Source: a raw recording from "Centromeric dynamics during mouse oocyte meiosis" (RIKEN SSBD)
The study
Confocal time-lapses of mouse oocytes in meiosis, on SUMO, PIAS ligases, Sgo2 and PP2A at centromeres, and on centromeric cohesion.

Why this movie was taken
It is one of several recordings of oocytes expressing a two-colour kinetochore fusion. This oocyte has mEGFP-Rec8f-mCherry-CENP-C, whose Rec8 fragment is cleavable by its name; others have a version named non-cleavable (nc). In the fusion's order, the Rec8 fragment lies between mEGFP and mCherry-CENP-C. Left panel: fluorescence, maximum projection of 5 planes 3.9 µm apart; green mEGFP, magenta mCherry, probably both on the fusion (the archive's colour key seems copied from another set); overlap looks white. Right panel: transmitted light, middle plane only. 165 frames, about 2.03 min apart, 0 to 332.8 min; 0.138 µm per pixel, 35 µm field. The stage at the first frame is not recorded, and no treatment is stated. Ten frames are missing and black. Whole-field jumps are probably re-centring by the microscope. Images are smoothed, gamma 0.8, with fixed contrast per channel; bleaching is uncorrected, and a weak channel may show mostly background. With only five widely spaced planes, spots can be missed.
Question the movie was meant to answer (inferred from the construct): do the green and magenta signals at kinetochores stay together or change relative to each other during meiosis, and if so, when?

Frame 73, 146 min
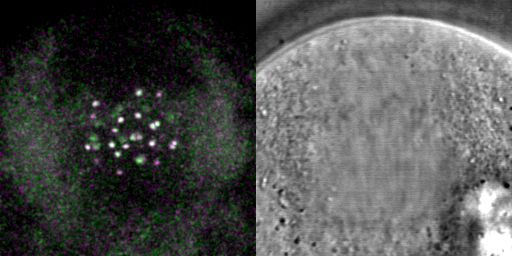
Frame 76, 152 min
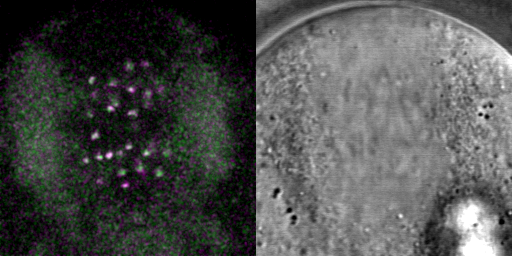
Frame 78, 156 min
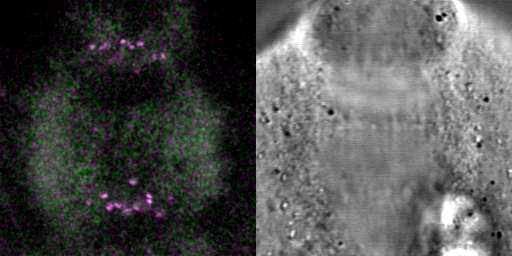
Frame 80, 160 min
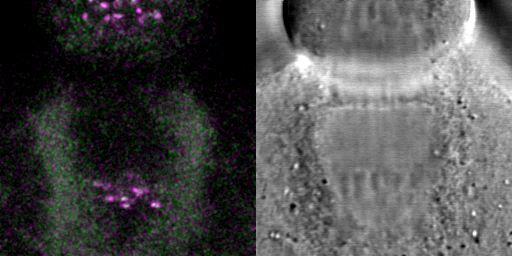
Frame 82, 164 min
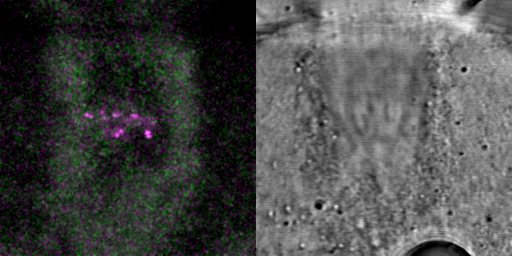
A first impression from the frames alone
Sensor loss trails homolog separation and may occur in two steps with a residual plateau. Seen: the array is already stretching at 150 min with mEGFP still present. The two rows are about 9 µm apart at 152 min, when mean mEGFP is still about 70% of its metaphase level. By the notes it then falls to about 50% (154), holds near 40% (156-160), drops to about 20% (162-164) and stays there to about 187 min. Known: separase must cut enough arm Rec8 for homologs to part. Inference: the kinetochore-tethered Rec8 fragment is cut more slowly than arm cohesin. A pause and second drop could mean a freely cut pool plus a partly protected or turning-over pool. The outer kinetochore set left the field near 160-162 min, so the second step could instead come from measuring only the retained set.

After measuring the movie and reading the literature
Kinetochore separase sensor partly fades as homologs part
In 4 of 4 mouse eggs a cleavable green tag at chromosome attachment sites lost roughly 40-70% of its relative signal around the time paired chromosomes parted, with no measurable delay in the 3 eggs that could be timed and no second step needed in the one tested.

No single kinetochore was tracked, no arm sensor was present and bleed-through was not measured, so protection and a lag shorter than about two minutes remain untested.

When homologous chromosomes part in meiosis I, separase cuts Rec8. The fusion carries a Rec8 fragment between mEGFP and mCherry-CENP-C, so cutting should turn kinetochores from white to magenta. The first reader proposed a lag, a pause, a second drop and a protected plateau.

The colour change is real: 4 of 4 cleavable oocytes lose green near anaphase I, and 2 of 2 non-cleavable ones keep it (L6 0.82-0.89, L5 0.87-1.00). In the main movie the ratio falls from 0.93 to 85% of that at frame 76, 62% at 77, 40% at 78 and about 28% by 81. The sets are already 9.5 µm apart at frame 76, so green does outlast visible parting.

That is not evidence of late onset. Sensor loss begins +1.2 min (-0.9 to 2.3) from parting here, -1.0 (-2.8 to 0.5) in L2 and +0.3 (-3.6 to 2.8) in L10; 0 of 3 differ from zero. A three-minute decay during fast movement would look the same (inference).

No second step is needed. In the one movie tested, one decay with a floor has the lower AIC in 6 of 6 settings, but only by 0.8-3.3. The late fall from 0.359 to 0.282 is about 2.3 sigma and is the tail that this decay predicts. Outer and retained sets agree roughly while both are visible.

The plateau is partly right. Residual green exceeds shifted positions (0.093 against 0.013). It is about 30% here, not 20%, and larger elsewhere: 42% in L2, about 52% in L3 and 60% in L10. Cleavage is thus incomplete by this measure, against a simple full-cleavage account, but bleed-through and new loading could raise it. The ratio later rises in L2, L3 and L10, and falls back in part in L3 and L10. The floor depends somewhat on spot threshold.

Projection gives only in-plane distance, averaging can hide single-kinetochore steps, and clipping makes percentages approximate. None explains the difference between constructs, although no control shares the main movie's date.

The source paper was not found; its file name implies that Figure S4A shows this sensor and its mutant. Nearest known is PMC12017502, with chromatin-tethered Rec8 and Scc1 sensors in mouse oocytes. Endogenous centromeric REC8 is cut later under Sgol2 (PMC8629431). What is left is a CENP-C version at finer sampling and an unexplained residual.

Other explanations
1. Two kinetic pools: for, a real residual and the late drift; against, no AIC gain in 6 of 6 settings in 1 movie, differences small. Averaging unlinked kinetochores could hide single-kinetochore steps. About 10%. 
2. True lag behind arm cohesin: for, +1.2 min in main; against, interval includes zero and L2 has the opposite sign. In L10 two fits disagree on loss onset (f6.2 weighted; f7.8), both compatible with no lag. Under ~2 min cannot be excluded. About 15%. 
3. Outer set leaving view: not needed; the retained set alone favours the same one-phase fit. 
4. Bleaching, focus, or movement between channels as the main cause: strongly disfavoured by 2 of 2 non-cleavable controls. Limits: neither is from the main movie's date (160210); mut L5 shares a date with L10. Mut L5 sags to 0.78-0.92 in f232-239, far less than the cleavable loss. 
5. Floor is local cytoplasm: not supported. 
6. Floor is bleed-through: not excluded. Residuals of ~30, 42, 52 and 60% argue against a constant bleed-through alone only if settings were equal (assumed). 
7. New synthesis or exchange: plausible, untested.

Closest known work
Nearest opened: PMC12017502 (passages): H2B-tethered Scc1 and Rec8 separase sensors in mouse oocytes, green/red ratios through meiosis I. Same readout and cell; differs in chromatin tether and 10-min sampling. Left as new: only the CENP-C tether at 2-min sampling and its residual, which the unread source paper may already report. 
PMC8629431 (passages): arm, centromeric and pericentromeric REC8 are lost at different times in mouse meiosis I; Sgol2 delays centromeric REC8 cleavage until after telophase I. Differs: endogenous cohesin, imaged by 3D-SIM. 
PMC4191886 (passages): centrosomal separase sensors are cut before chromosomal ones in human cells, so site-dependent timing is a known kind. Differs: mitosis, not kinetochores. 
PMC12436617 (passages): chromosome-targeted Scc1 sensor in wild-type and separase-null mouse oocytes. 
PMC9656630 (passages): review; Rec8 S482 needed for sensor cleavage. 
PMC6858450 and PMC7993350: search results only, not opened.

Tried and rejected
A low-threshold first pass admitted noise and hit its 60-spot cap; replaced. Its threshold matters: thr 0.08 gives metaphase 0.78 and a floor of 34%, against 0.93 and 29% at the default, so the floor is method-dependent. Some k-means separations were corrupted by stray spots or loss of a set (L2 f1, L10 f1, main f81) and were not used. L3 was not timed because of its polar view. The two-step model was not favoured; a lag was not detected. Possible data effects: the projection gives only in-plane separation and can miss spots between planes; per-frame averages can hide steps; 16-26% of fluorescence-panel pixels are zero in f75-82 and some bright metaphase pixels are saturated, so percentages are approximate. These affect both constructs and do not explain why only the cleavable one loses green.

